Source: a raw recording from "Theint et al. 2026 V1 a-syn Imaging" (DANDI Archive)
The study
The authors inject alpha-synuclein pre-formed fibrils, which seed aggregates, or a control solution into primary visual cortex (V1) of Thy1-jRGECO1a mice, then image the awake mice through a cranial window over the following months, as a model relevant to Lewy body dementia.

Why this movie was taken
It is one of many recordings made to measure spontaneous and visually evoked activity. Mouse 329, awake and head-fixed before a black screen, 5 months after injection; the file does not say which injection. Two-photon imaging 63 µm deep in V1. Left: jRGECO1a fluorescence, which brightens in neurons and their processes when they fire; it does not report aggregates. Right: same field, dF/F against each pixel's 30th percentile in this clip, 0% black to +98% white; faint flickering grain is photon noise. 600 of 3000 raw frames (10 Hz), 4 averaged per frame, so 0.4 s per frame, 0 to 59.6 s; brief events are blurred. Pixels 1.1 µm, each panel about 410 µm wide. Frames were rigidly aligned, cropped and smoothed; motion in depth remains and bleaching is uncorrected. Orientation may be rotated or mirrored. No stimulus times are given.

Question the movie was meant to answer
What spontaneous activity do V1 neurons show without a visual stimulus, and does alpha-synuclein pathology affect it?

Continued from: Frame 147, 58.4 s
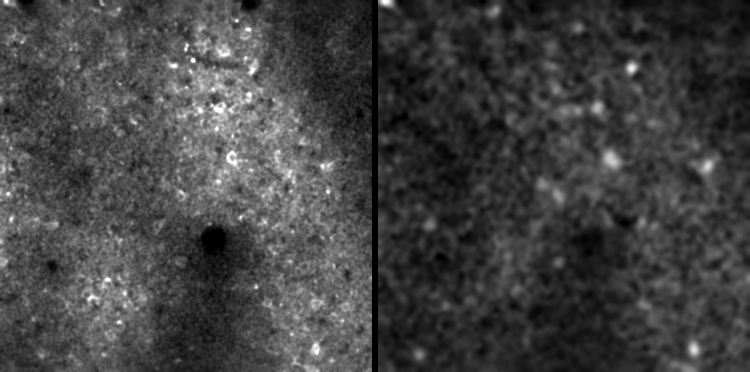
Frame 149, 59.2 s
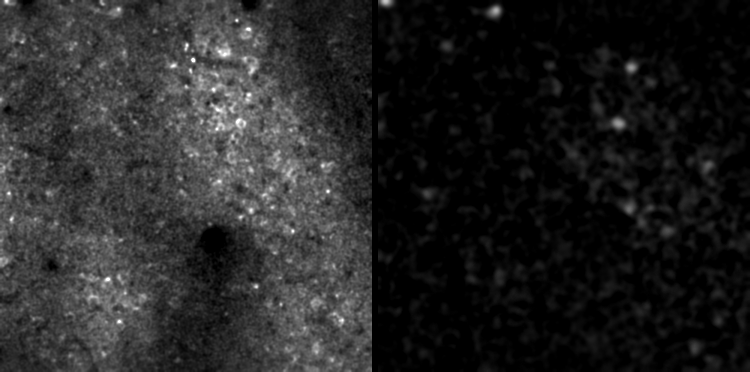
The broad rise lasts one more frame, and firing peaks within it before the network falls almost silent. At 58.8 s two adjoining sites beside the vessel jump to become as bright as any in the field, alongside a soma and two edge sites near the top that also strengthen. The ring-shaped soma above the vessel weakens. Neuropil barely changes between these two moments, so the selective jumps show real firing, perhaps under shared local input.

Neuropil collapses from about 20% to 1% above rest by 59.2 s. The pair keeps weak remnants in place, and sites near the top, far right and lower right also dim in place. A fall this fast is within what jRGECO1a allows once firing stops (PMC6181368), and fine texture changes only a little, so an abrupt end to the drive is enough to explain it. A soma above the vessel rises now as everything around it falls, which suggests it has just begun to fire.

As the clip nears its end, V1 shows sparse firing in changing sets of neurons with brief field-wide rises. Without the injection's identity or a comparison mouse, this cannot show whether alpha-synuclein altered it.

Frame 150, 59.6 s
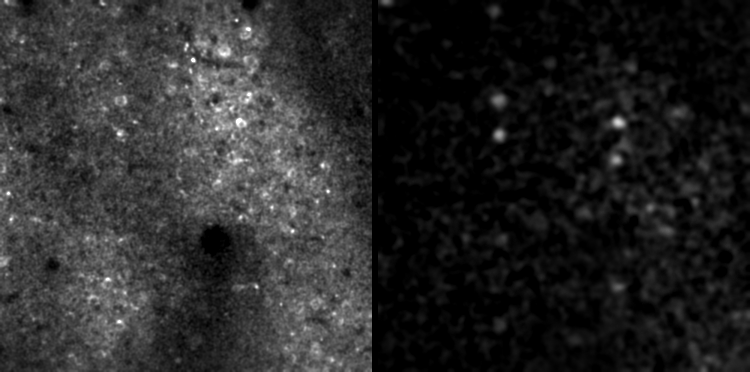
Against near-silent neuropil, the network ends the clip with a few neurons becoming active as the earlier group fades. The soma above the vessel that stood out at 59.2 s brightens further in place, so it is still spiking. A compact site below it, probably the edge of the ring-shaped soma that led at 58.4 s, brightens again after fading at 59.2 s, which suggests a second burst. Two neighbouring cells at upper left, one ring-shaped, rise from baseline together. Shared input could link them. The tissue's fine texture is steady between these last two moments, so firing is more likely than a common return to focus.

One member of the pair beside the vessel is nearly gone while the other stays faint, and the sites near the top dim in place, as expected when calcium is cleared and the sensor decays. This last turnover fits the sparse, changing firing seen throughout.

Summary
At this shallow depth in V1, excitatory neurons expressing jRGECO1a report spiking as brief calcium rises over densely packed neurites. The many ring-shaped somata place the plane in upper layer 2. Activity without a visual stimulus was sparse and shifting. Single neurons fired against quiet neuropil at 27.6, 33.2, 36.0, 40.0–40.8, 47.2–48.0 and 52.4–52.8 s. The sensor halves its signal within 110–180 ms in such mice (PMC6181368), so the longer of these signals mean sustained spiking, not slow decay. Small groups fired in staggered runs at 20.0–22.4, 30.8–32.4, 36.8–38.8 and 55.6–56.8 s. Neuropil also rose across the field for 0.4 to about 2 s, near 11.2, 21.2–22.8, 25.6, 29.6, 34.0, 37.6, 50.4 and 58.4 s. Puncta that do not respond to calcium did not brighten with it, which rules out a general brightening of the image. Through most of these rises the tissue's fine texture did not change more than usual, so they are probably real shared activity. At 50.4 and 58.4 s texture did change, so motion probably contributes there.

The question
This movie answers the first part. Spontaneous activity here consists of sparse bursts in changing sets of neurons, plus brief field-wide neuropil rises of roughly 10–20%. The best evidence for single-cell firing is the bursts against dark neuropil, and for shared activity the rises at 11.2, 25.6 and 37.6 s, which come without a visible change of plane. Small depth shifts cannot be excluded, and the source of the shared drive is not recorded. Arousal is one candidate, but in other mice locomotion in darkness changed the baseline of V1 pyramidal cells little on average (PMC5946730).

It does not answer whether alpha-synuclein pathology alters activity. The injection is not given, the sensor does not report aggregates, and there is no control. Group comparison needs event rates and correlations across many mice of known injection.

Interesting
1. The soma at the vessel's upper margin fired in repeated episodes, near 0.4–1.6, 9.6, 20.0, 27.6, 30.8, 40.0–41.2, 47.2–48.0 and 50.8 s, most often when the neuropil was silent, and it stayed quiet in many of the broad rises. Two other cells fired about as often, so it is one of a few very active neurons, where the typical active site fired about twice. It may be driven by separate input or be unusually excitable; I am fairly sure of the pattern, not of a cause. Tracking these cells across sessions, then staining for phosphorylated alpha-synuclein, would test whether excitability relates to pathology.

2. A few compact puncta, including one near the top, stay bright in raw fluorescence with little change. They are probably jRGECO1a trapped in lysosomes, a known feature of this sensor (PMC4846379, PMC6181368); lipofuscin is the main alternative. Since alpha-synuclein is also cleared by lysosomes, comparing puncta between fibril and control mice, with LAMP-1 staining and emission spectra, could be informative.

3. Some neuropil rises last a single 0.4 s frame (25.6 s), while another builds and fades over more than three seconds (20.4–23.6 s). The short ones could be single volleys and the long one a change of state. I am fairly sure of the difference in duration, not its cause. Unaveraged imaging with pupil and running records would separate them.

